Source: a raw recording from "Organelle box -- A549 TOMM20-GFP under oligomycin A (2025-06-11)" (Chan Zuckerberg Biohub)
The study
Live, uninfected A549 human lung adenocarcinoma cells, endogenously GFP-tagged at TOMM20 (mitochondrial outer membrane), were given oligomycin A (0.5 or 5 µM), which blocks mitochondrial ATP synthase, or the vehicle DMSO, 3 h or 21 h before the first frame. Each of the six conditions has one well with nine fields.

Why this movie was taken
It is one field of well 06 (oligomycin A 5 µM, given 3 h before the first frame), part of a collection pairing organelle reporters with brightfield and a nuclear stain; it was not chosen for what it shows. Top left: TOMM20-GFP. Top right: brightfield, one plane. Bottom left: nuclear stain. Bottom right: merge, GFP green, nuclei magenta. Spinning-disk confocal, 0.349 µm per pixel; 3 frames, at 3, 4 and 5 h after treatment, so cells can move, divide or detach unseen between them. GFP is a maximum projection that may not span the whole cell depth. Fluorescence is reduced in size, gamma 0.7, fixed contrast; the brightest parts can saturate. Bleaching, drift and focus are uncorrected. There is no pre-treatment frame; the time-matched DMSO control is another well (04).

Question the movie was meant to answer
Do mitochondrial labelling, cell shape or nuclei change between 3 and 5 h after 5 µM oligomycin A, and if so how?

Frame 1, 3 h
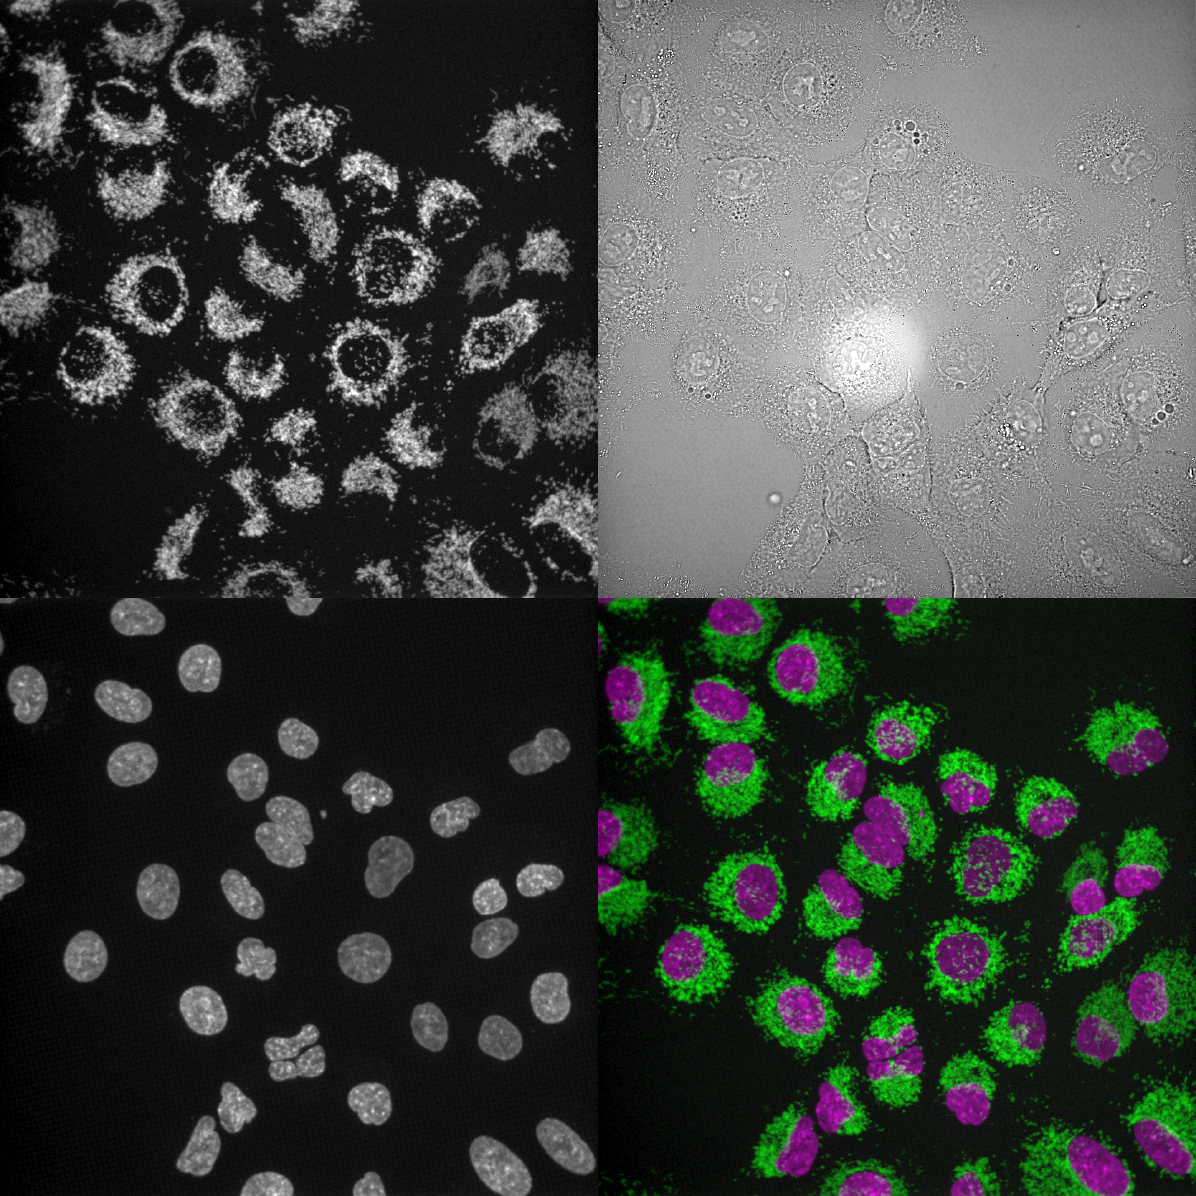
These A549 cells make ATP by glycolysis in the cytosol and by oxidative phosphorylation in mitochondria, where the respiratory chain pumps protons out and ATP synthase lets them back in to drive ATP production. Oligomycin A blocks the synthase's proton channel, which slows respiration and removes that ATP source. Glycolysis can often cover the deficit in cultured cancer cells. TOMM20, a receptor of the outer-membrane protein import complex, marks where mitochondria are and how they are shaped, but not their ATP output or membrane potential.

At 3 h, the mitochondria are mostly short rods and dots, packed in rings or one-sided crescents around the nucleus, with sparse pieces reaching the thin cell margins. A time-matched DMSO field has long, curving tubules instead, so this network has probably fragmented under the drug, although one control field and no pre-treatment frame leave some doubt. Blocking ATP synthase fragments mitochondria in other cells (PMC11089353); AMPK-promoted, DRP1-driven fission is one possible route, untested here. TOMM20 signal varies between neighbours.

The cells seem to be coping: most remain spread and attached, with visible nucleoli, and a few hold round vesicles, possibly lipid droplets or vacuoles. Most nuclei are smooth ovals, though several are deeply lobed, including a tightly apposed group. None shows clear mitotic chromosomes or the compact, shattered chromatin of apoptosis.

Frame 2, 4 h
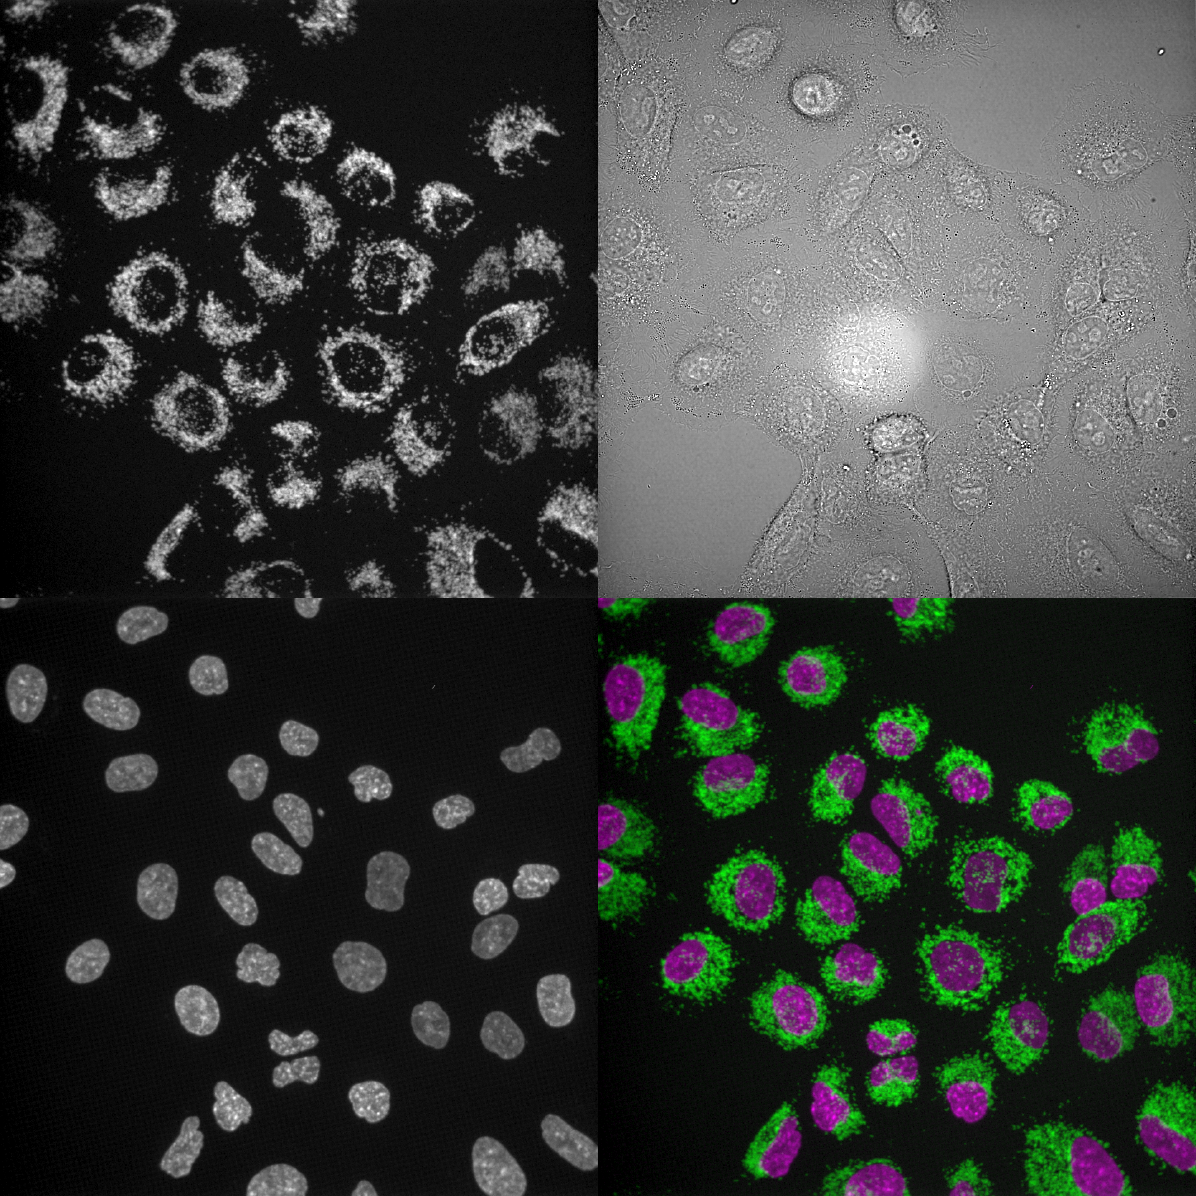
The cells are still holding together an hour later, but a few are pulling in their margins. Near the upper edge, one spread cell has contracted into a more compact, refractile body, with a tighter mitochondrial ring and a nuclear outline reduced from about 230 to 175 µm²; the upper cell of the lobed-nucleus pair has also become more compact. Actomyosin contraction or weakened adhesion could do this, as could early mitotic rounding or ordinary motility, though neither nucleus shows condensed chromosomes.

The mitochondria remain mostly perinuclear, and many now look more dot-like, with fewer pieces at the margins. Continued fission or inward transport would fit, but focus and dimming could hide thin peripheral mitochondria. In the DMSO field, tubules also shorten and draw inward over this hour, so this further change cannot be credited to oligomycin; culture or imaging stress may drive it.

The pressed-together central nuclei have moved apart, each flanked by an outward-facing mitochondrial crescent, and the lobed group now resolves into two separated nuclei. These look like neighbouring cells, possibly sisters, rather than fragmenting nuclei. No apoptotic chromatin appears, so most cells look viable, though nothing here reports their ATP.

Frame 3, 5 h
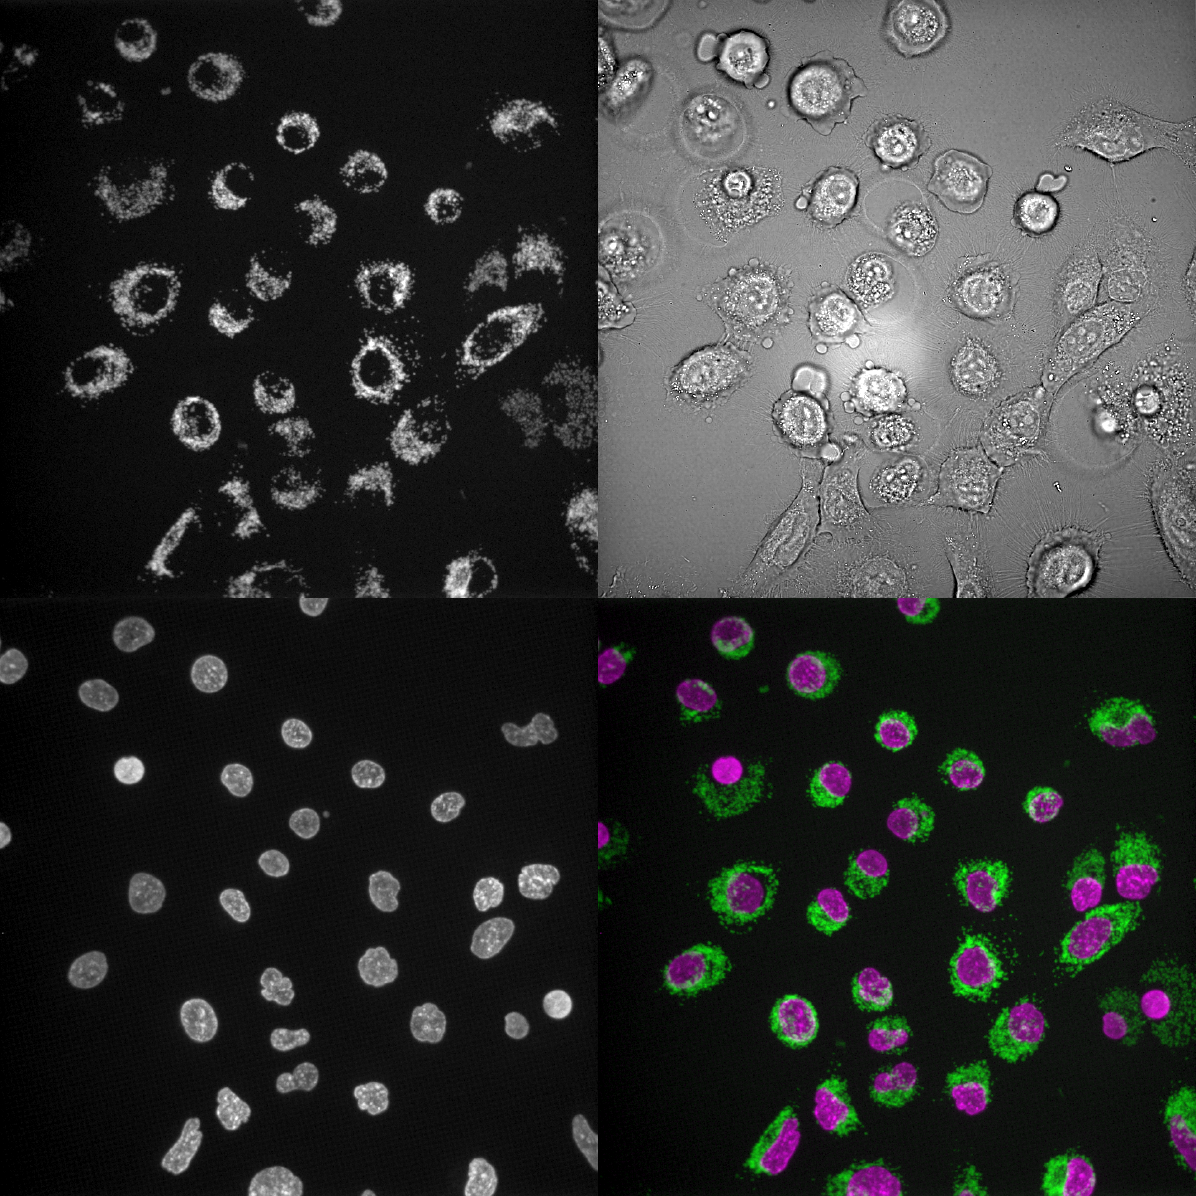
Many cells have lost control of shape and volume within this hour, and at least three appear to be dying. Most of the spread sheet has rounded up, leaving retraction fibres. Many DMSO cells also round up at 5 h, so rounding itself probably reflects a stress shared across wells, such as light or culture conditions. Large, thin membrane balloons around at least eight cells are different: none appears in the DMSO field, so oligomycin may worsen the injury. Cell swelling with weakened cortex-membrane attachment, as in ATP-depleted cells (PMC3513597), would explain them.

In one upper-left cell and two neighbours at the right, oval, textured nuclei of 200–225 µm² have shrunk to smooth discs of 75–105 µm², two of them strikingly bright. Their TOMM20 stays broadly scattered and has faded, although the right-hand pair was already dim. Pyknosis without fragmentation, alongside ballooning, suggests necrotic rather than classical apoptotic death. Other nuclei are smaller and rounder, and their mitochondria form tighter rings, probably squeezed inward by rounding rather than transported.

A right-hand cluster and several lower cells remain spread, so sensitivity varies. Spread cells also persist among rounded ones in DMSO, so this need not reflect glycolytic reserve.

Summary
A549 cells draw ATP from glycolysis and from mitochondrial ATP synthase, whose proton channel oligomycin blocks. TOMM20 shows where mitochondria lie, not ATP or membrane potential.

At 3 h most cells were spread, with short rod- and dot-like mitochondria in perinuclear rings or crescents, where a DMSO field had long tubules. At 4 h most were still attached, but a few had contracted, including one near the upper edge, and touching nuclei had separated. By 5 h most cells had rounded up, many with retraction fibres or blebs, and at least eight carried large membrane balloons. Nuclei were smaller in outline and mitochondria confined to tighter rings. Three cells had shrunken, smooth nuclei, two of them very bright, with faint, scattered TOMM20, suggesting necrosis. Several cells at the right and lower edge stayed spread. Rounding also swept through many DMSO cells at 5 h, so energy failure cannot explain the whole sequence; fragmentation at 3 h and ballooning at 5 h are the likelier oligomycin effects.

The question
Partly. All three features change, modestly from 3 to 4 h and strongly from 4 to 5 h, but much of this is not specific to oligomycin. In one DMSO field, cells also round up and tubules shorten; median nuclear outline falls about 20% from 4 to 5 h, against about 30% here, and total TOMM20 signal roughly halves from 3 to 5 h in both. Bleaching and rounding beyond the imaged depth could contribute to that fading, so it does not measure loss of mitochondria. What sets 5 µM apart is short mitochondria already present at 3 h and large balloons at 5 h, both seen in three fields of this well and not in the DMSO field. A further change in mitochondrial length from 3 to 5 h is not established as a drug effect. With one well per condition and one DMSO field compared, well differences remain possible.

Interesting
First, ballooning may need two hits. A field given 5 µM for 21 h still has spread cells and tubules at its first frame, and shows some rounding without large balloons two hours later, so blocked ATP synthase alone need not kill. Recent oligomycin plus imaging or culture stress might exceed what the cells can power. This is speculative; an unimaged 5 h well and reduced light would test it. The two central nuclei, now in ballooned cells, shrink from about 195 to 100 µm² without brightening, perhaps as cytoskeletal tension is lost.

Second, the three cells with compact, smooth nuclei keep broad, scattered TOMM20 at 5 h, while many rounded neighbours have compact rings. They may have lost membrane integrity while still spread, taking a different route from rounding. I am moderately confident; imaging every few minutes with a membrane-impermeant dye and annexin V would test it.

Third, a touching cluster at the right stays spread from 3 to 5 h, close to two dying cells; its TOMM20 falls only about 10–20% in the last hour, against roughly 40–60% in measured rounded, ballooned and dying cells. Stronger adhesion, a flatter shape that stays within the imaged depth, or greater stress tolerance could explain this. The sparing is clear, its cause unknown; single-cell ATP sensors and full-depth stacks, in DMSO and drug alike, could separate these.

